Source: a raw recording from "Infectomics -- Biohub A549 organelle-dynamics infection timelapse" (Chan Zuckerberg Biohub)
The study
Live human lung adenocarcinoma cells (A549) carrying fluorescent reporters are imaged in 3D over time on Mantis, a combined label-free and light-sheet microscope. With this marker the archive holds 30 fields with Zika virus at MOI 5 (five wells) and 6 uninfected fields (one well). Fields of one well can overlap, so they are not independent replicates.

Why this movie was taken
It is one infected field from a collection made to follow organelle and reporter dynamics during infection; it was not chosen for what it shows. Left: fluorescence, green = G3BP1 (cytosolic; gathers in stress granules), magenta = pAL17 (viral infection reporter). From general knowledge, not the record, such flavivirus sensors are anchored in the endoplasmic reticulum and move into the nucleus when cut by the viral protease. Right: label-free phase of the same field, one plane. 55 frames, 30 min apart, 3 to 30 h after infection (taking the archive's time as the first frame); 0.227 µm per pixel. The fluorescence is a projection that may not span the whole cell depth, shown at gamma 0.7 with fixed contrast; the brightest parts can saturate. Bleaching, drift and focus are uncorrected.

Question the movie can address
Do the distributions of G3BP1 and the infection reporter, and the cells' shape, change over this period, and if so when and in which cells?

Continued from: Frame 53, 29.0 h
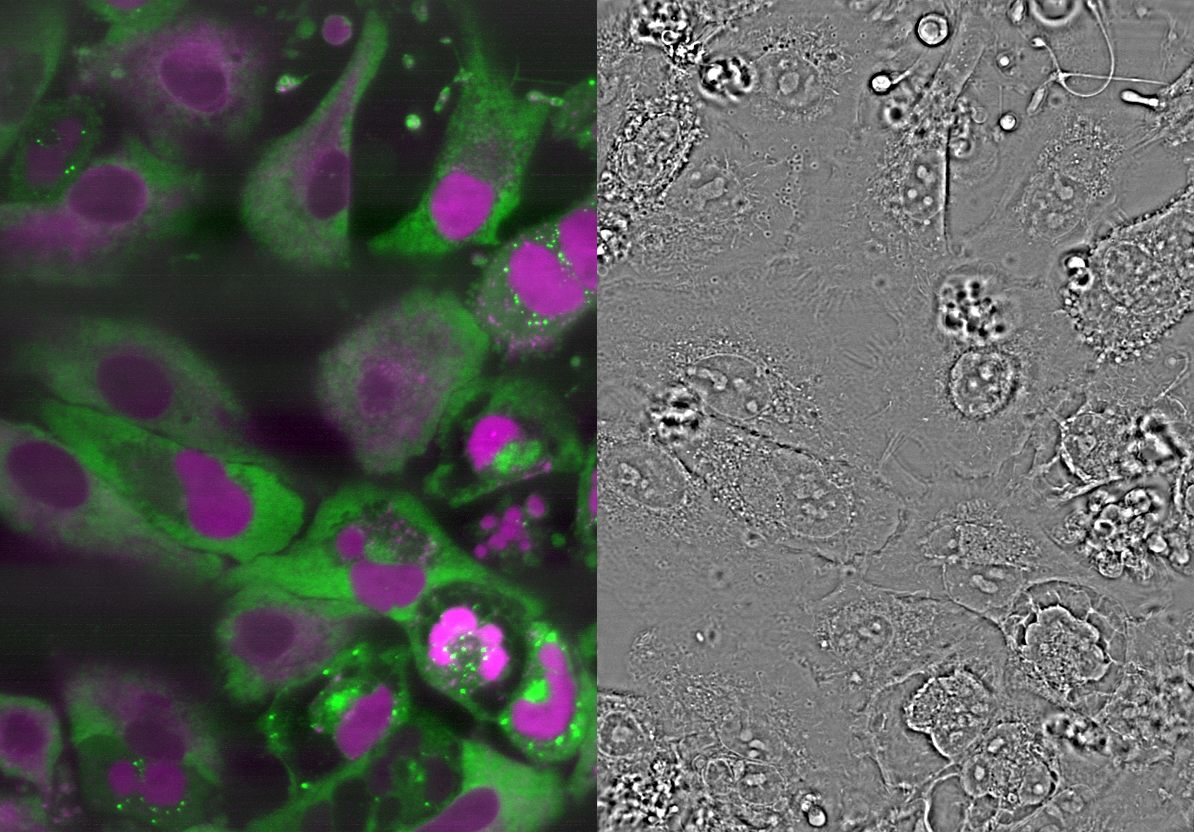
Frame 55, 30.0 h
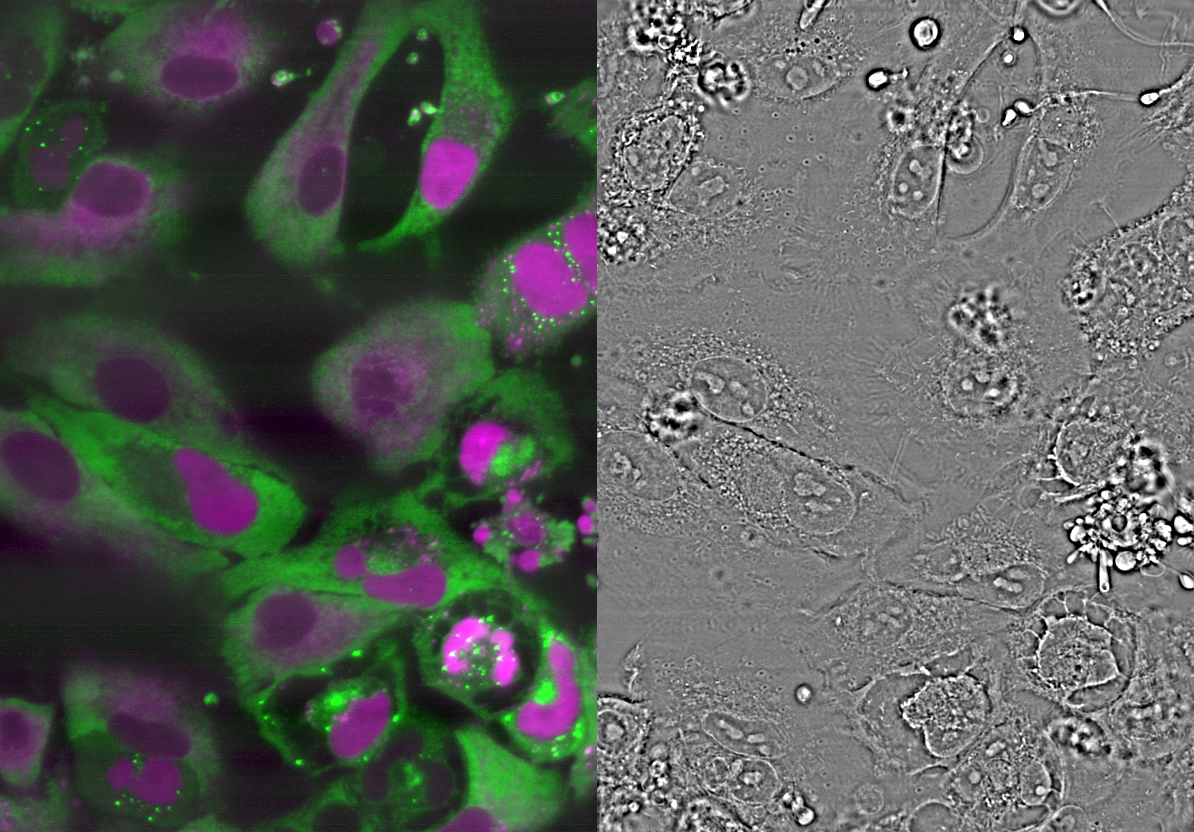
The dying cell with the fragmented nucleus is now parcelling itself into apoptotic bodies. Its reporter-filled globes, clustered at 29.0 h, move apart so that several sit at its margin by 30.0 h, while phase shows rounded and finger-like blebs pushing out. G3BP1, nearly absent at 29.0 h, reappears in the blebs and small puncta from 29.5 h. I was therefore too quick to read its disappearance as loss; some cytosol was probably outside the projection and remains membrane-enclosed, which fits apoptosis before secondary rupture.

Survivors hold different states to the end. The granular multinucleate cell at the right edge keeps its puncta around reporter-filled nuclei, the vacuolated cells stay attached, and the hollow-nucleus cells retain pooled G3BP1. The upper-right cell narrows into a tapered, tailed shape with smooth G3BP1, which could be migration or early retraction. Several reporter-poor cells remain spread and smooth. Over 27 h, infection-associated changes were thus asynchronous: strong nuclear reporter accompanied most late damage, but granules did not predict fate.

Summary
Zika-exposed lung epithelial cells move through sensor cleavage, stress signalling and damage on separate schedules. At 3 h G3BP1 is diffuse and most nuclei are reporter-poor. Nuclear reporter, presumably released by viral protease, rises first in one daughter of an early division, from about 6 h, reaching twice its cytoplasm by 7 h. Several cells follow by 9.5–10 h and more by 14 h, while others remain low.

G3BP1 granules appear in one cell at 7.0 h and dissolve by 8.0 h. A binucleate cell forms them at 8.0 h and keeps them until about 26 h, consistent with stalled translation that can resume or persist. From 13.5 h, some cells gather G3BP1 beside the nucleus, at condensates or possibly replication sites.

Vacuole-like spaces, plausibly swollen ER, open from 12 h and spread by 18 h. Some cells survive with them until 30 h; others collapse abruptly. Blebbing deaths start at 10.5–11 h and recur from 12.5 h; one nucleus fragments at 29 h, supporting apoptosis. Neighbours spread into some vacated spaces, and reporter-poor cells still divide at 26–26.5 h.

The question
Yes: both distributions and cell shape change, asynchronously. The 3 and 14 h frames show reporter moving from cytoplasm to nuclei in many, but not all, cells. Frames at 7, 14 and 21.5 h show G3BP1 granules, perinuclear pooling and vacuolation; frames at 21.5 and 30 h show blebbing and fragmentation. Most severe damage occurs in cells with strong nuclear reporter, but one reporter-poor vacuolated cell dies at 20.5 h, and granules form with or without nuclear reporter and do not predict fate.

Two uninfected fields of one other well, over the same hours, keep nuclei dark and G3BP1 diffuse, without the granule bursts or progressive vacuolation seen here, though a few cells die or divide. A field from another infected well shows nuclear reporter, granules and vacuolation again. That links the changes to infection at the level of the field. In single cells cause is only partly answered: low reporter does not prove absence of infection, and neither viral RNA nor caspases are marked.

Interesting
First, several nuclei become indented or crescent-shaped around a zone that pools G3BP1 (21.5 and 30 h). G3BP1 overlaps viral double-stranded RNA and co-purifies with replication complexes in other Zika-infected cells (PMC6613768), so it may be joining replication sites, or merely concentrating in thick cytoplasm. Staining dsRNA, NS3 and ER, with a free fluorescent protein as a volume control, would test it.

Second, granules last about an hour in one cell but about 18 h in another. Differences in PKR signalling or phosphatase feedback could explain this. I am confident in the timing, not the mechanism. Puromycin labelling, eIF2α phosphorylation and PKR knockout would help.

Third, sisters share early steps but not always fate. Both lower-right sisters gain nuclear reporter soon after dividing at 9.0 h and vacuolate at 12.0 and 13.5 h. Both daughters of the first division also fill their nuclei, yet by 23 h one vacuolates while the other forms brief granules and is still spread, though tapering, at 30 h. Inherited infection with later divergence is plausible; two pairs give low confidence. Comparing sister correlations with matched neighbours, and using a cleavage-resistant sensor, would separate inheritance, local infection and passive entry.

